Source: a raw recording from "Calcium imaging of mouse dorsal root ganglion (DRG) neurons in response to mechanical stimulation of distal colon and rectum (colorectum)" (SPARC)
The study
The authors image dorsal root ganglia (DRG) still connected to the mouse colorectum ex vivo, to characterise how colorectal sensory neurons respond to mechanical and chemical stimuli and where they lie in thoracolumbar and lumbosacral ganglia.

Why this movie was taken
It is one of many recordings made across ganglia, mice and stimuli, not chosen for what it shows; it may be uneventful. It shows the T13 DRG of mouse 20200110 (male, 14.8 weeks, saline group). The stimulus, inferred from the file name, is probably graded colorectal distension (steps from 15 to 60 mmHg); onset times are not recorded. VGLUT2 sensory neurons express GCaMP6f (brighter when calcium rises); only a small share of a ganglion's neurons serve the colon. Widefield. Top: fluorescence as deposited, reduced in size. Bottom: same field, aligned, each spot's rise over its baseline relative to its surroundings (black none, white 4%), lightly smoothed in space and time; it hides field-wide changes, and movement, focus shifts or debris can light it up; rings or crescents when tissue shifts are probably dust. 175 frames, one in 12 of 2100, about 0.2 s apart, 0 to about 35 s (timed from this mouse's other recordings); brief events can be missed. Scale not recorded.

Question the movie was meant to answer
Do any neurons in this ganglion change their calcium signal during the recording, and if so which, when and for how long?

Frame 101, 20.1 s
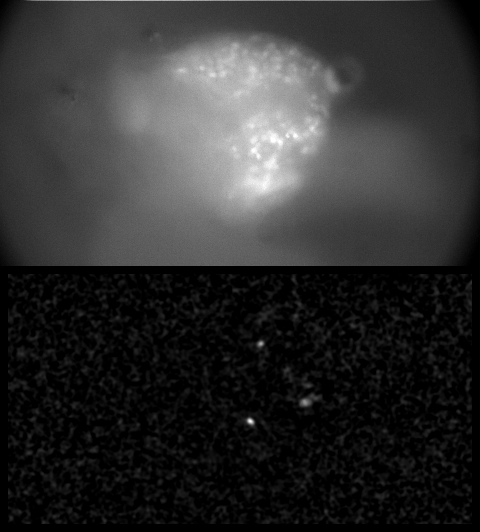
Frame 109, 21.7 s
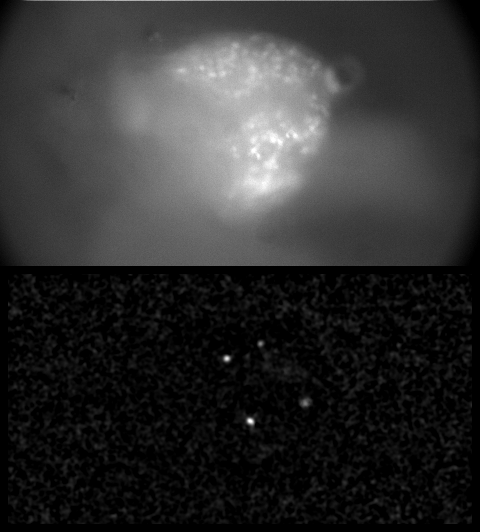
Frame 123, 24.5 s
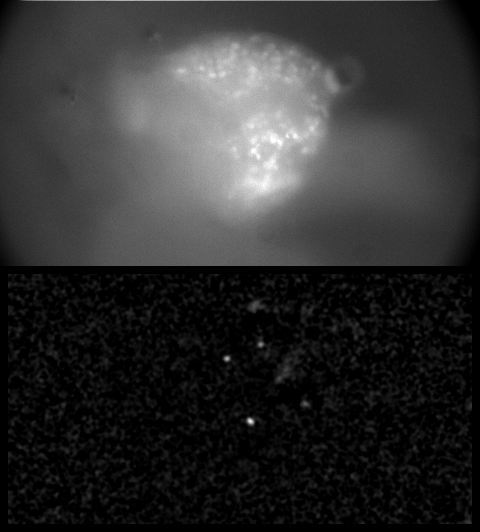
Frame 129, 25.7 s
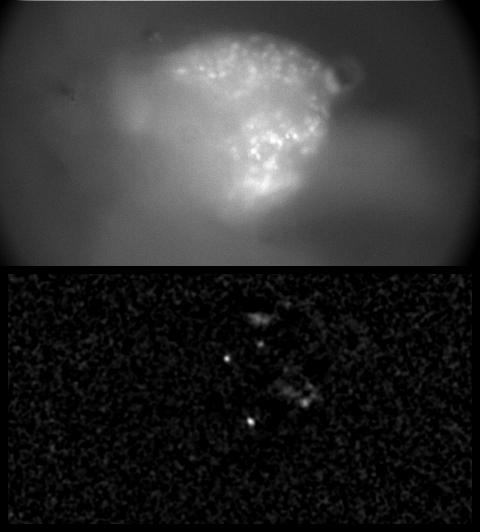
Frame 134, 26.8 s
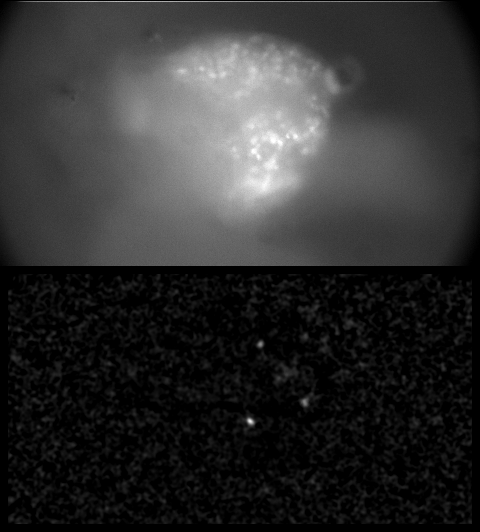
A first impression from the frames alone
Two neighbouring neurons seem to trade activity: one drops to half while the other fires, then recovers when it stops. Seen: the inner rim cell is strong to about 19.9 s and falls to about half by 20.9 s, just as the third neuron rises from 20.1 s. It stays mostly weak through the third neuron's bout and climbs again from about 27.4 to 28.6 s, after the third neuron goes quiet near 26.8 s. The deeper cell of the second cluster hardly changes, so a field-wide cause is unlikely. My notes described each time course but not this opposition. Established: DRG somata can influence one another through satellite glia and transmitters such as ATP and GABA, but coupling reported in DRG is often excitatory, so suppression between two somata would be unusual. Inference: opposite receptive properties, cross-suppression, or chance. Against it, both are raised near 24.9 s, and the third neuron's flickers at 28 and 30 s leave the inner rim cell unaffected. The surround subtraction could also create a false dip if the neighbour lies inside the surround.

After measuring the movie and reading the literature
Two ganglion neurons alternate once, probably by coincidence
In one recording of a mouse sensory ganglion, one neuron's calcium signal sagged by about a third while another fired and then recovered; the change is real, but it was seen once, and opposed pairs are no commoner within a recording than between cells recorded at different times.

What cannot be tested comes first: nothing here can show cause. Stimulus times are unrecorded, the pair's opposition occurs once, and no receptor was blocked.

A T13 ganglion still attached to the colorectum contains a few neurons whose calcium changes over this 35-s recording. The claim was that two of them trade activity: the inner rim cell (A) sags while a third neuron (B) fires, and recovers when B stops.

The opposition is in the pixels. In the as-deposited panel, without surround subtraction, A goes 190.6, 187.5, then 191.3 grey levels before, during and after B's bout, while B goes 180.4, 189.0, 180.9. A loses about 35-40% of its rise, less than the reported half. Spot width is steady and none of 387 control spots matches it. Spatial reduction or frame skipping could not make such a dip.

Cross-suppression is not supported. The cells lie about nine spot-widths apart. A's fall and B's rise start together within error, 19.7 and 19.8 s. A is back to its earlier level at 24.5-25.5 s with B still active, and later flickers of B bring no comparable dip. B is also opposed to a rim cell 81 px away. In this mouse, equally strong opposition in some 13-s window occurs in 19 of 158 same-movie pairs and in 57 of 437 pairs from different movies, which cannot interact. Opposition is what slow, independent signals produce.

Some results went the other way. Ring-subtracted traces first showed extra opposition among near pairs (16/62); it came mainly from pairs within 22 px and vanished without rings. No circular shift of A against B is as negative, and only 0.6% of B-bout alignments with cells of other recordings are, so a pair named in advance would be notable. This one was chosen by eye from many.

A by-product is stimulus timing. The tissue shifts in roughly 5-s holds with 1.6-s gaps, as in the same mouse's other distension movie but in neither shear movie, which fits the paper's 5-s pressure steps. I infer that both changes begin at step 3 onset. Yet A climbs during step 4 and B does not repeat its bout, so neither follows pressure cleanly. Motion explains 45% of A's variance in the window, but the opposition survives its removal (partial r about -0.5). B also bursts during shear, when A is silent; of two raised neighbours there, neither dips and recovers.

I commit to independent activity, perhaps with shared distension timing (about 83%); direct suppression about 5%. The source-paper passages I read do not mention it. GABAergic restraint in DRG is published at population level and spontaneous somatic activity is documented. What remains is one coincidence, of low interest.

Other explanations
1. Surround-subtraction artefact for A-B: refuted; raw means show it and B lies outside my rings (6-11, 12-18 px). <2%. It does create false opposition in closer pairs.
2. Movement or focus: shifts at 19.5, about 24.3 and 26 s; motion terms explain 44-45% of A's variance in the window, 18-22% of B's. Against: partial r stays -0.51 to -0.55, width steady, fall gradual, C does not follow. About 7% as main cause; may add to the dip.
3. Opposite receptive properties to distension: timing fits step 3 but not step 4. About 10%, inside the shared-timing share.
4. Cross-suppression by B through glia or GABA. For: simultaneous opposite change, return after B stops. Against: no lag although calcium decay should trail the fall in firing, partial recovery with B still active, no effect of flickers, distance, no excess over independent pairs, 0 of 2 elevated neighbours in shear. About 5%. Needed tests: full-rate file, repeats with A raised, receptor block; none can be run here.
5. Bleaching: monotonic, cannot dip and recover.
6. Projection, averaging or excerpting: the image is spatially reduced and one frame in 12 is kept. Mixing light from B into A would raise A, not lower it. B's bout lasts about 30 kept frames and A's sag at least 20, so subsampling cannot make them, though it hides spike order. The panel's smoothing and ring subtraction exaggerated the depth of the dip only.

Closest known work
Nearest opened for the claimed mechanism: PMC10549771 (passages): parvalbumin-positive neurons tonically restrain nociceptor calcium responses in mouse DRG, attributed to GABA. Same: one group of DRG neurons lowering others' somatic activity. Differs: deletion of a class, tonic, no second-scale pair.
PMC9847955 (passages): GABA filtering of nociceptive spikes in DRG and activity-dependent vesicular GABA release. Differs: nerve/root recordings, applied GABA or transplanted cells, no soma pair.
Nearest opened for my explanation: PMC11017743 (passages): spontaneous somatic calcium activity in DRG, silenced by nerve block. Differs: inflamed L4 in vivo, GCaMP6s.
Search entries only, not opened: PMC12140901 (clustered co-firing), PMC4549732 (cross-excitation), opposite sign; PMC4635984 (glial P2X7-P2Y1 control of P2X3 expression), slower.
No paper found in the searches shows one DRG soma suppressing an individual other within seconds. What is left as new is one uncontrolled coincidence.

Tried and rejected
My first base rate (65/194 pairs at -0.65) used a looser threshold than the pair's own -0.77 and included ring-contaminated near pairs; at -0.77 it is 43/194 against 166/934 independent. The detrended near-pair excess was traced to pairs within 22 px and disappeared without rings. In the shear movie B and (247,80) or (230,101) reach -0.80 and -0.87 in a best window, but both cells simply decline: (247,80) +4.4, +2.8, -1.2% and (230,101) +2.8, +1.4, +0.7% before, during and after B's bout; the unelevated (218,74) goes -0.05, -0.30, +1.02%, a hint too small to use. Lag analysis gave a broad trough, about -1.8 to +3 s, without direction.

